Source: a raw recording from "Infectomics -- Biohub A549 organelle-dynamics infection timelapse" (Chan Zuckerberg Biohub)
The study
The archive films live A549 human lung adenocarcinoma cells carrying fluorescent reporters, uninfected or infected with Zika or dengue virus, in 3D over time on Mantis, a correlative label-free and light-sheet microscope. This experiment has 30 fields labelled dengue, MOI 5, and 6 labelled uninfected; some well labels or treatments are doubtful, so comparisons between wells need care.

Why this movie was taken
It is one of many fields recorded routinely, not chosen for what it shows, and it may be uneventful. This well is labelled dengue virus, MOI 5. Left panel: green is SEC61B (endoplasmic reticulum), magenta is pAL40 (viral infection reporter). From general knowledge, not the record, such sensors are anchored in the endoplasmic reticulum and are released to the nucleus when cut by the viral protease. Right panel: label-free phase of the same field, one plane. 67 frames, 30 min apart, from 3 to 36 h after infection (archive timing); 0.227 µm per pixel. Fluorescence is a projection that may not span the full cell depth, shown at gamma 0.7 with fixed contrast; bright parts can saturate. Bleaching, drift and focus are uncorrected.

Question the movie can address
Do the distribution and brightness of the two markers, and the cells' shape and number, change over time, and do cells differ?

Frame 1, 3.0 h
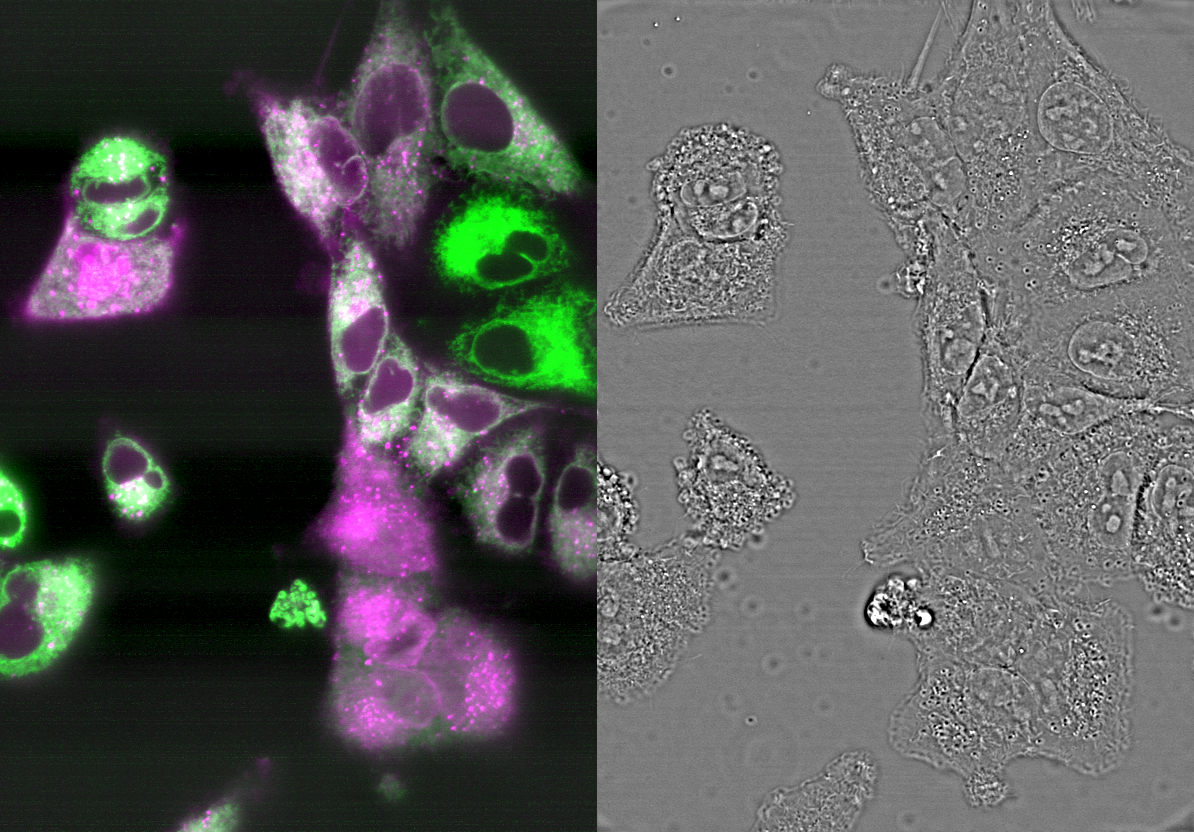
These A549 lung epithelial cells carry two reporters on the organelle dengue virus exploits. SEC61B, a translocon subunit, marks the endoplasmic reticulum (ER) and the nuclear envelope continuous with it. In other work, dengue RNA is translated at the ER into one polyprotein, cut partly by the viral NS2B-NS3 protease, and the membranes are then remodelled into replication sites. If pAL40 works like similar sensors, that protease would free it from the ER to enter the nucleus, so the movie asks when, and in which cells, this happens.

At 3 h, most cells look intact: they are spread and adherent, with SEC61B forming a perinuclear network and crisp nuclear rims. In most of them pAL40 overlaps this ER and leaves the nucleus darker, as expected before much protease accumulates. The weak nuclear signal may be baseline leakage or out-of-focus light, so it is not evidence of infection. Cells already differ greatly: some are SEC61B-rich with little pAL40, while a lower cluster is pAL40-rich with little SEC61B, probably reflecting uneven expression. Its pAL40 puncta may be lysosomes or aggregates. Several cells have lobed or paired nuclei. One compact, refractile cluster of SEC61B-bright vesicles beside this cluster is probably a dead-cell remnant, too early to blame on dengue.

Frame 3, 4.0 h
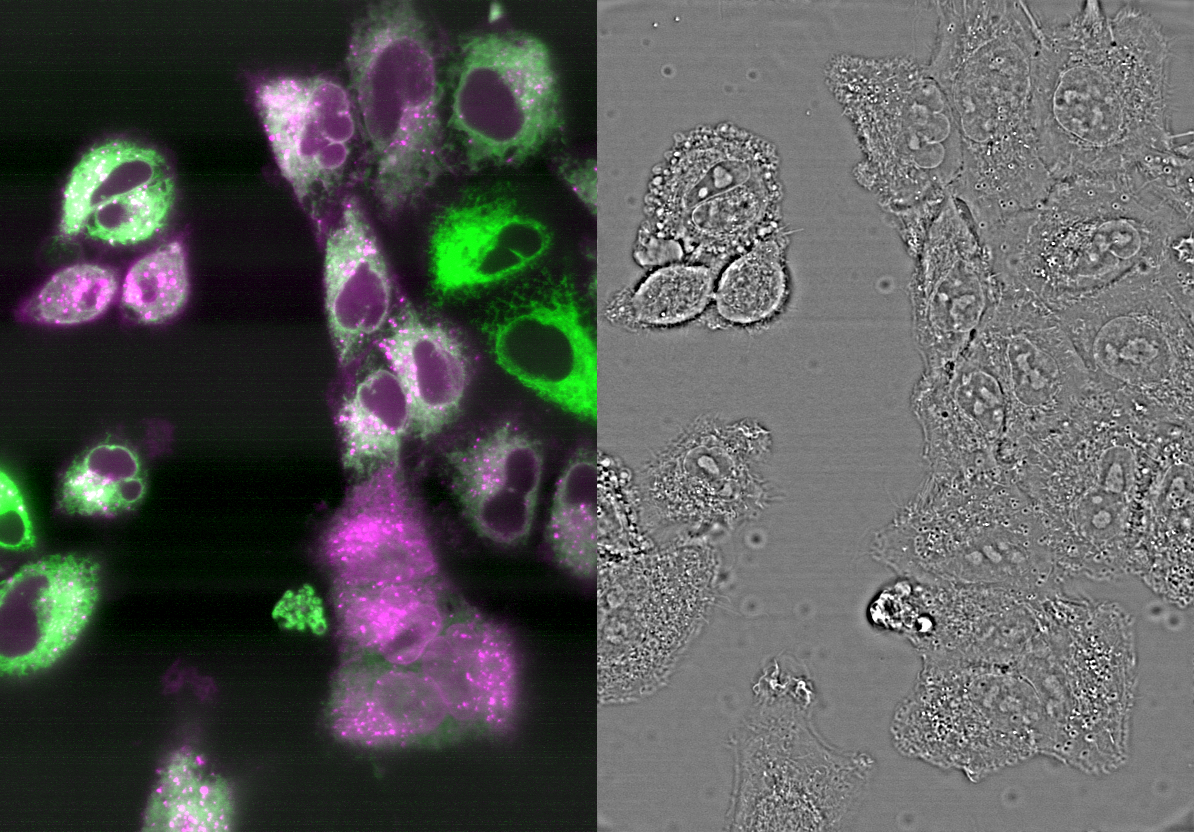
One cell has divided, so the cell cycle is still running in at least part of this population. The pAL40-rich cell touching the paired-nucleus SEC61B-rich cell lost its flat, spread shape and was a smooth sphere at 3.5 h. By 4 h two smaller, still partly rounded daughters lie in its place, both carrying pAL40 puncta and SEC61B-labelled ER. In other mammalian cells, rounding comes from loosened adhesion and cortical tension, and the ER is pushed outward from the spindle, which fits the peripheral SEC61B at 3.5 h. Because the nuclear envelope opens during mitosis, pAL40 near the daughters' centres could have mixed there without viral cleavage.

Elsewhere, pAL40 mostly stays in the cytoplasm, so there is no clear sign of protease release. The uppermost cell at the edge of the sheet now shows a more deeply lobed nucleus, perhaps through turning or reshaping. Below, a separate cell has crawled farther into view behind a ruffled front, so motility also persists.

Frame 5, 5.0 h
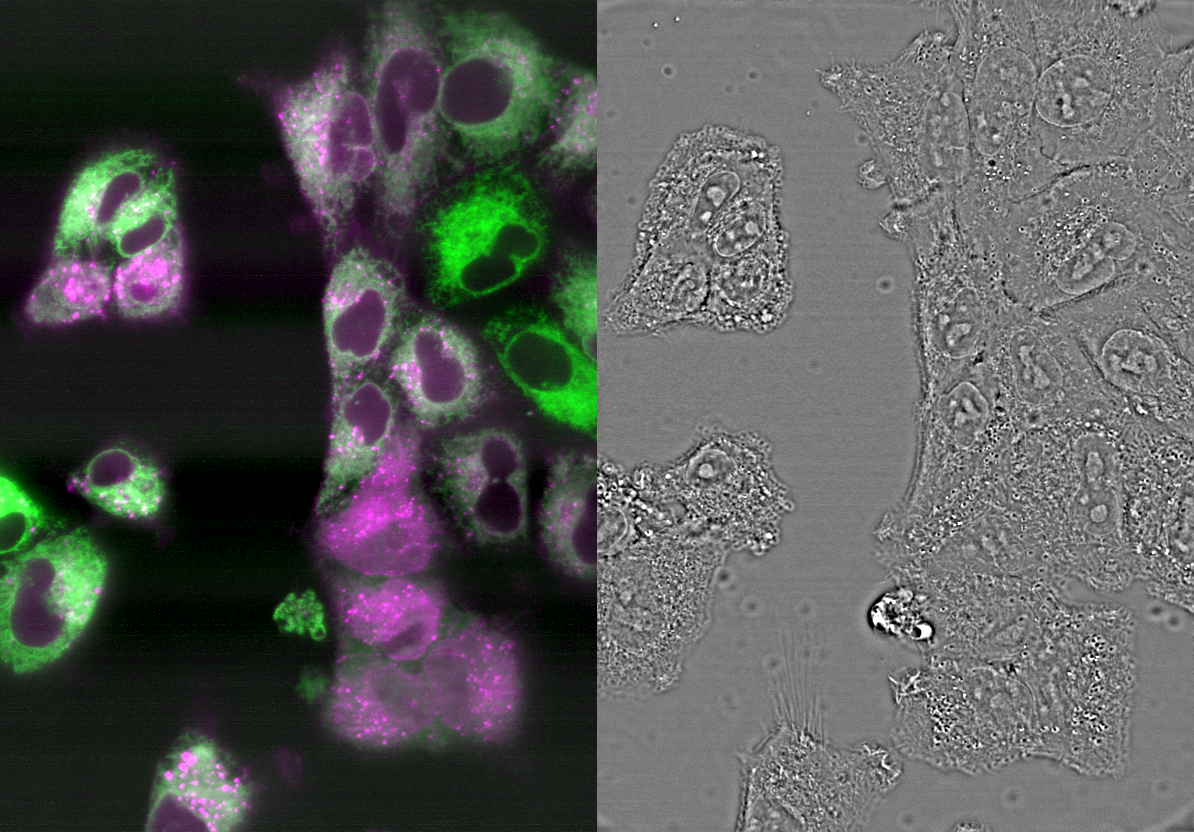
The new daughters are leaving mitosis: they flatten, regain contact with each other and with the SEC61B-rich neighbour, and the group becomes one compact island with a common outline. Phase loses their bright rounded borders by 4.5 h, and by 5 h internal nuclear structure, probably reassembling nucleoli, is visible. Readhesion and cortical relaxation would explain this quick respreading. SEC61B again fills their cytoplasm, and pAL40 puncta crowd around dimmer nuclear centres, so the reporter shows no sustained nuclear gain after division.

The separate cell below has reversed its advance. Its ruffled front has pulled back, leaving fine straight strands, probably retraction fibres still anchored to the substrate, while a ruffle forms at another corner. This looks like repolarisation rather than toxicity.

The uppermost edge cell's nuclear lobes change into an elongated, creased profile, supporting turning or reshaping. Elsewhere, pAL40 stays mainly cytoplasmic, giving no clear evidence of protease cleavage.

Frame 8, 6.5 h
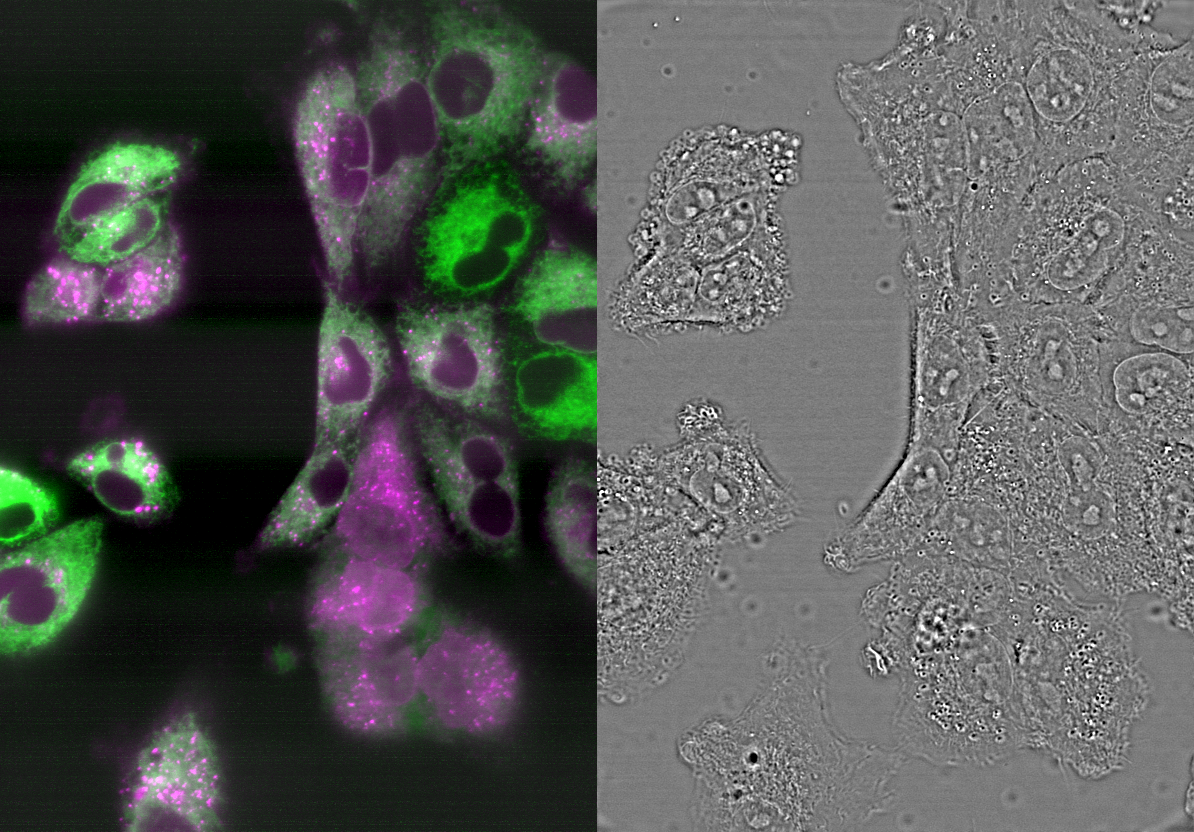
The pAL40-rich cluster has picked up the dead-cell remnant at its margin, though whether it engulfs it is open. The remnant is drawn onto the neighbouring cell by 5.5 h and lies within its outline near the nucleus at 6.5 h, less refractile in phase and breaking into vesicle-like bodies. Its SEC61B signal drops out along the way. Engulfment with acidification or digestion could explain this, and in other work epithelial cells can clear dead neighbours this way. Equally, the remnant may simply be riding on the cell's upper surface, outside the imaged fluorescence depth.

The sheet's edge remains motile: one cell steadily extends a pointed protrusion into the gap, while the smooth, concave edge above it suggests tension, probably from actomyosin. The separate lower cell respreads with a broad lamella, supporting repolarisation.

A small SEC61B-rich cell carries a little rimmed compartment that was already beside its nucleus at 3 h. It changes position as the cell turns but stays apart from or barely touching the main nucleus, so it is a micronucleus-like body or a lobe joined out of view. pAL40 shows no sustained nuclear gain, so protease activity remains undetected.

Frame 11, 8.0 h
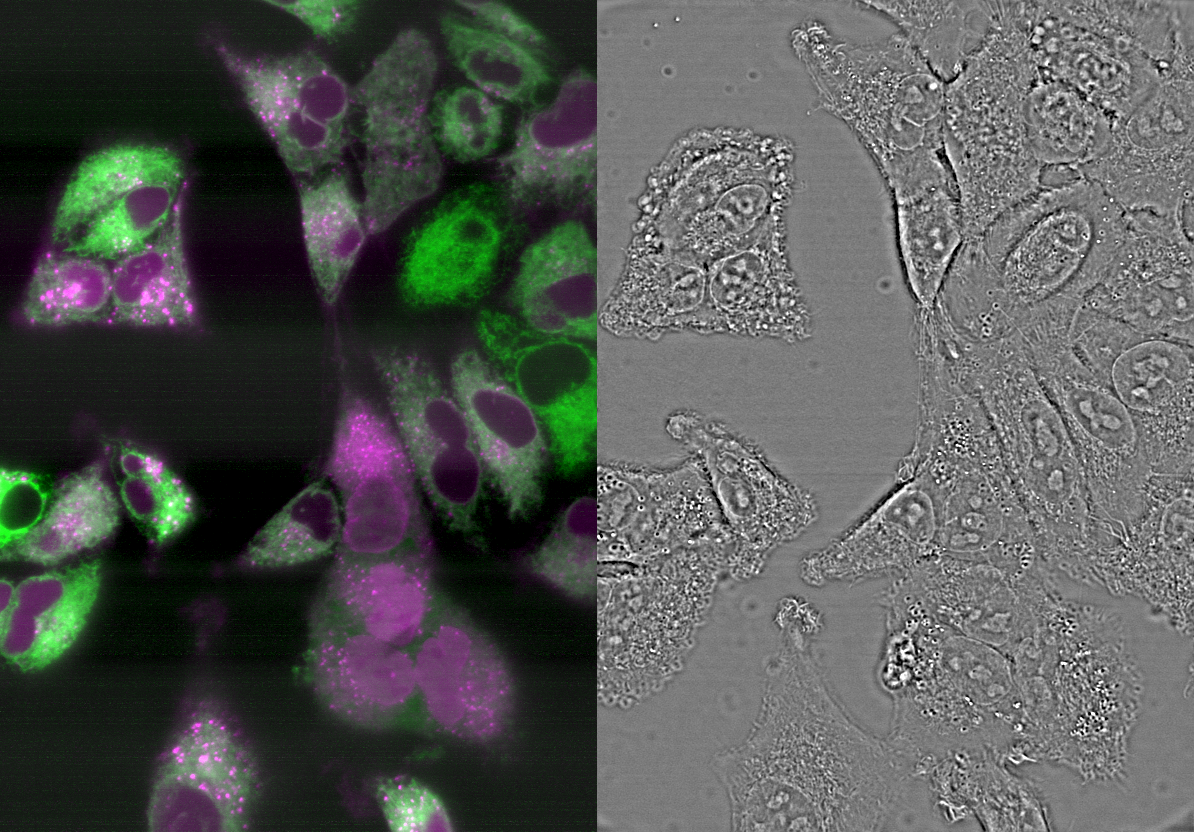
At least one more cell completes division, so dengue, if present, has not yet stopped the cell cycle throughout the field. Near the top of the sheet, a flat cell rounds into a smooth sphere by 7.5 h, and two compact SEC61B-labelled daughters replace it by 8 h. A cell at the opposite edge rounds at 7 h and respreads with a lobed or paired nucleus, probably another mitosis, but part of it is out of view.

At the gap, the slender edge cell pulls its rear upward, stretching its link to the pointed neighbour until only a fine strand remains. Actomyosin tension overcoming adhesion would explain this.

The remnant returns to its host's margin as a compact refractile cluster, and SEC61B-labelled vesicles are visible in it again. That favours attachment to the cell surface over digestion.

In the lower pAL40-rich cells, signal overlaps nuclei seen in phase, but similar patches existed at 6.5 h; high expression or out-of-focus light remains as plausible as cleavage. Elsewhere, nuclei, including those of the first daughters, stay darker than the brightest cytoplasmic pAL40.

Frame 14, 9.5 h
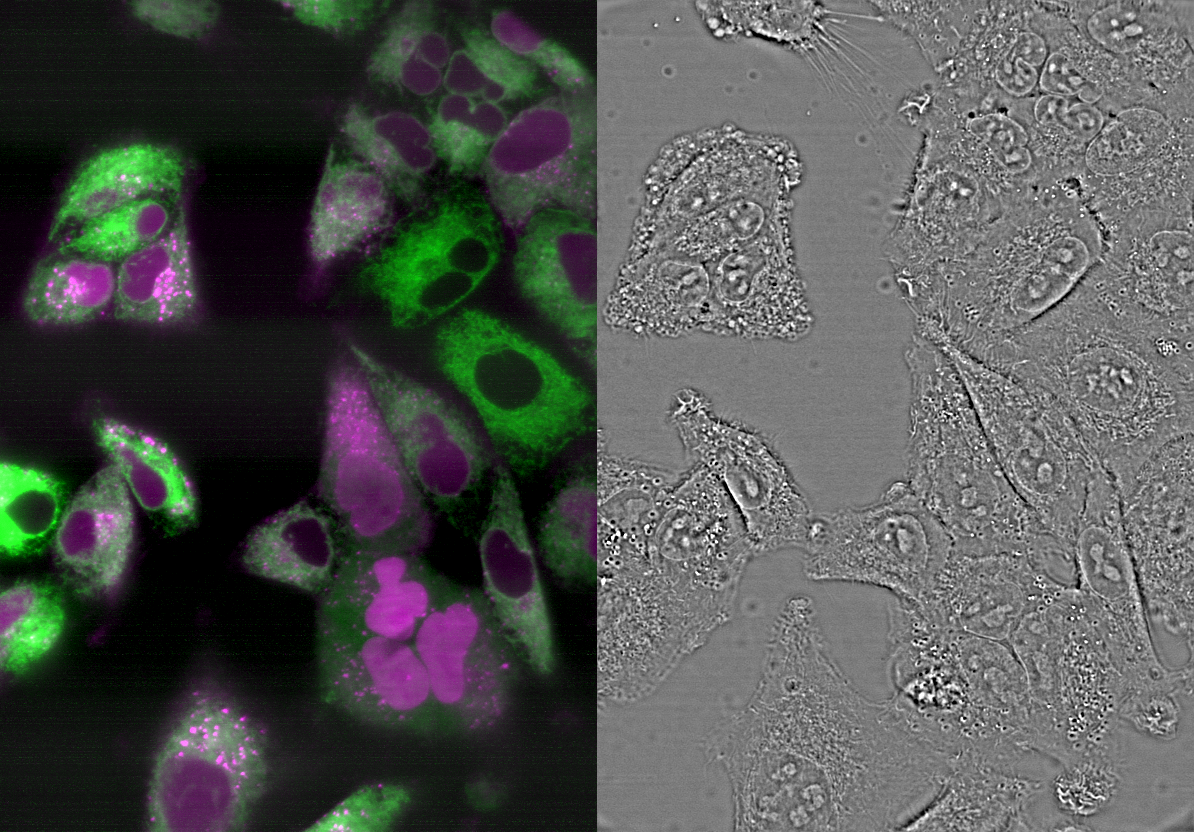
Protease cleavage of pAL40 now looks likely in the lower pAL40-rich group. Its three nuclei gain signal together, visibly by 8.5 h and strongly by 9 h, while the surrounding cytoplasm dims and loses many of its puncta. This redistribution holds at 9.5 h, so it is more than the overlap I left open at 8 h. The cells stay flat with intact-looking nuclei in phase, which argues against mixing through mitosis. Dengue NS2B-NS3 releasing the ER-bound sensor would explain it, although stress or leakage remains possible without a viral marker. The close timing suggests shared cytoplasm or sister cells. The pAL40-rich cell just above keeps its cytoplasmic puncta, so high expression alone does not explain the shift.

Elsewhere the cells remain active. A flat cell near the top becomes two compact daughters by 8.5 h, which then respread. The uppermost edge cell breaks away, leaving long retraction fibres, and across the gap two edge cells make contact.

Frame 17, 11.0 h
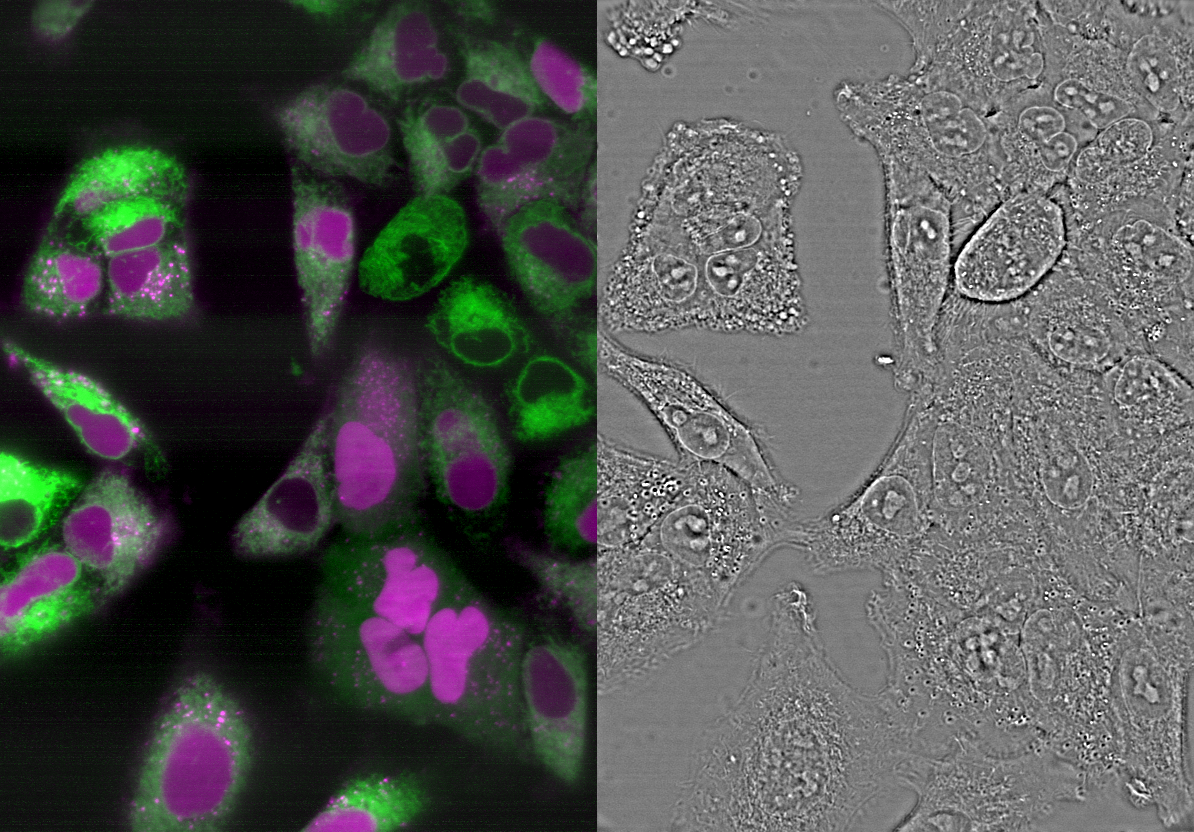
PAL40 release now appears in more cells, at different times, which supports cleavage following each cell's own course of infection. The pAL40-rich cell above the first trio begins to respond: its nucleus brightens through 10.5 and 11 h while the ER-side haze and puncta fade. The large lower cell does so more gently. A slender cell at the sheet edge gains nuclear signal from 10 h and keeps gaining while spread; it had rounded briefly at 8.5 h and its nuclear outline was then hard to see, so mixing through an opened envelope could have contributed there. In the island, including the earlier daughters, nuclear gain is modest and puncta remain, so release there is probably partial. A triangular cell at the gap keeps a dark nucleus. Unequal viral dose or protease accumulation could explain this spread, though stress is not excluded.

Division continues alongside. An SEC61B-rich cell rounds and loses its nuclear rim by 10 h, becomes two daughters by 10.5 h, and SEC61B outlines their reassembled envelopes by 11 h. Its neighbour, with the paired nucleus, rounds at 11 h and its rims disappear, probably entering mitosis. Both carry too little pAL40 to reveal whether they are infected.

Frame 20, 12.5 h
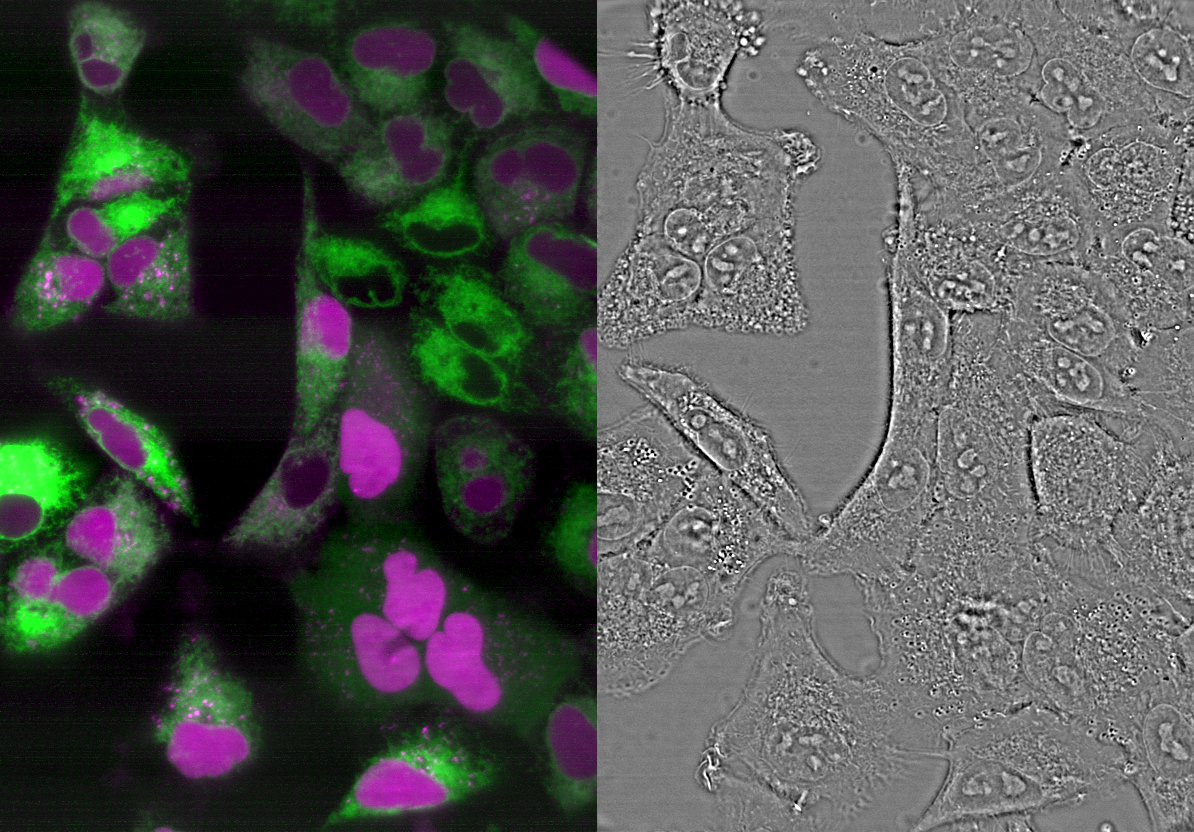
The system goes on with two programmes at once: dividing, and releasing pAL40. In the pAL40-rich cell above the trio, the ER-side haze and puncta fade further while its nucleus stays strongly labelled, consistent with continuing cleavage. The trio looks steady, so its sensor may be largely spent. A cell in the left cluster gains a little nuclear signal, but the triangular gap cell still does not, so cells remain out of step.

The paired-nucleus SEC61B-rich cell did divide: two compact daughters appear by 11.5 h, and SEC61B rims mark their envelopes by 12 h. One has a single nucleus, but the other's is split by SEC61B-lined folds into two compartments, so chromosomes may have been gathered unevenly and the parent's abnormal nuclear form is partly passed on.

The large lower cell contracts abruptly at 11.5 h, leaving retraction fibres, then respreads with a more strongly labelled nucleus. Reversal argues against death; its nuclear dip at 11.5 h may reflect depth missed by the projection.

A blebbing cell crawls in from above and touches the island by 12.5 h, while the slender edge cell joins the triangular one along a taut edge.

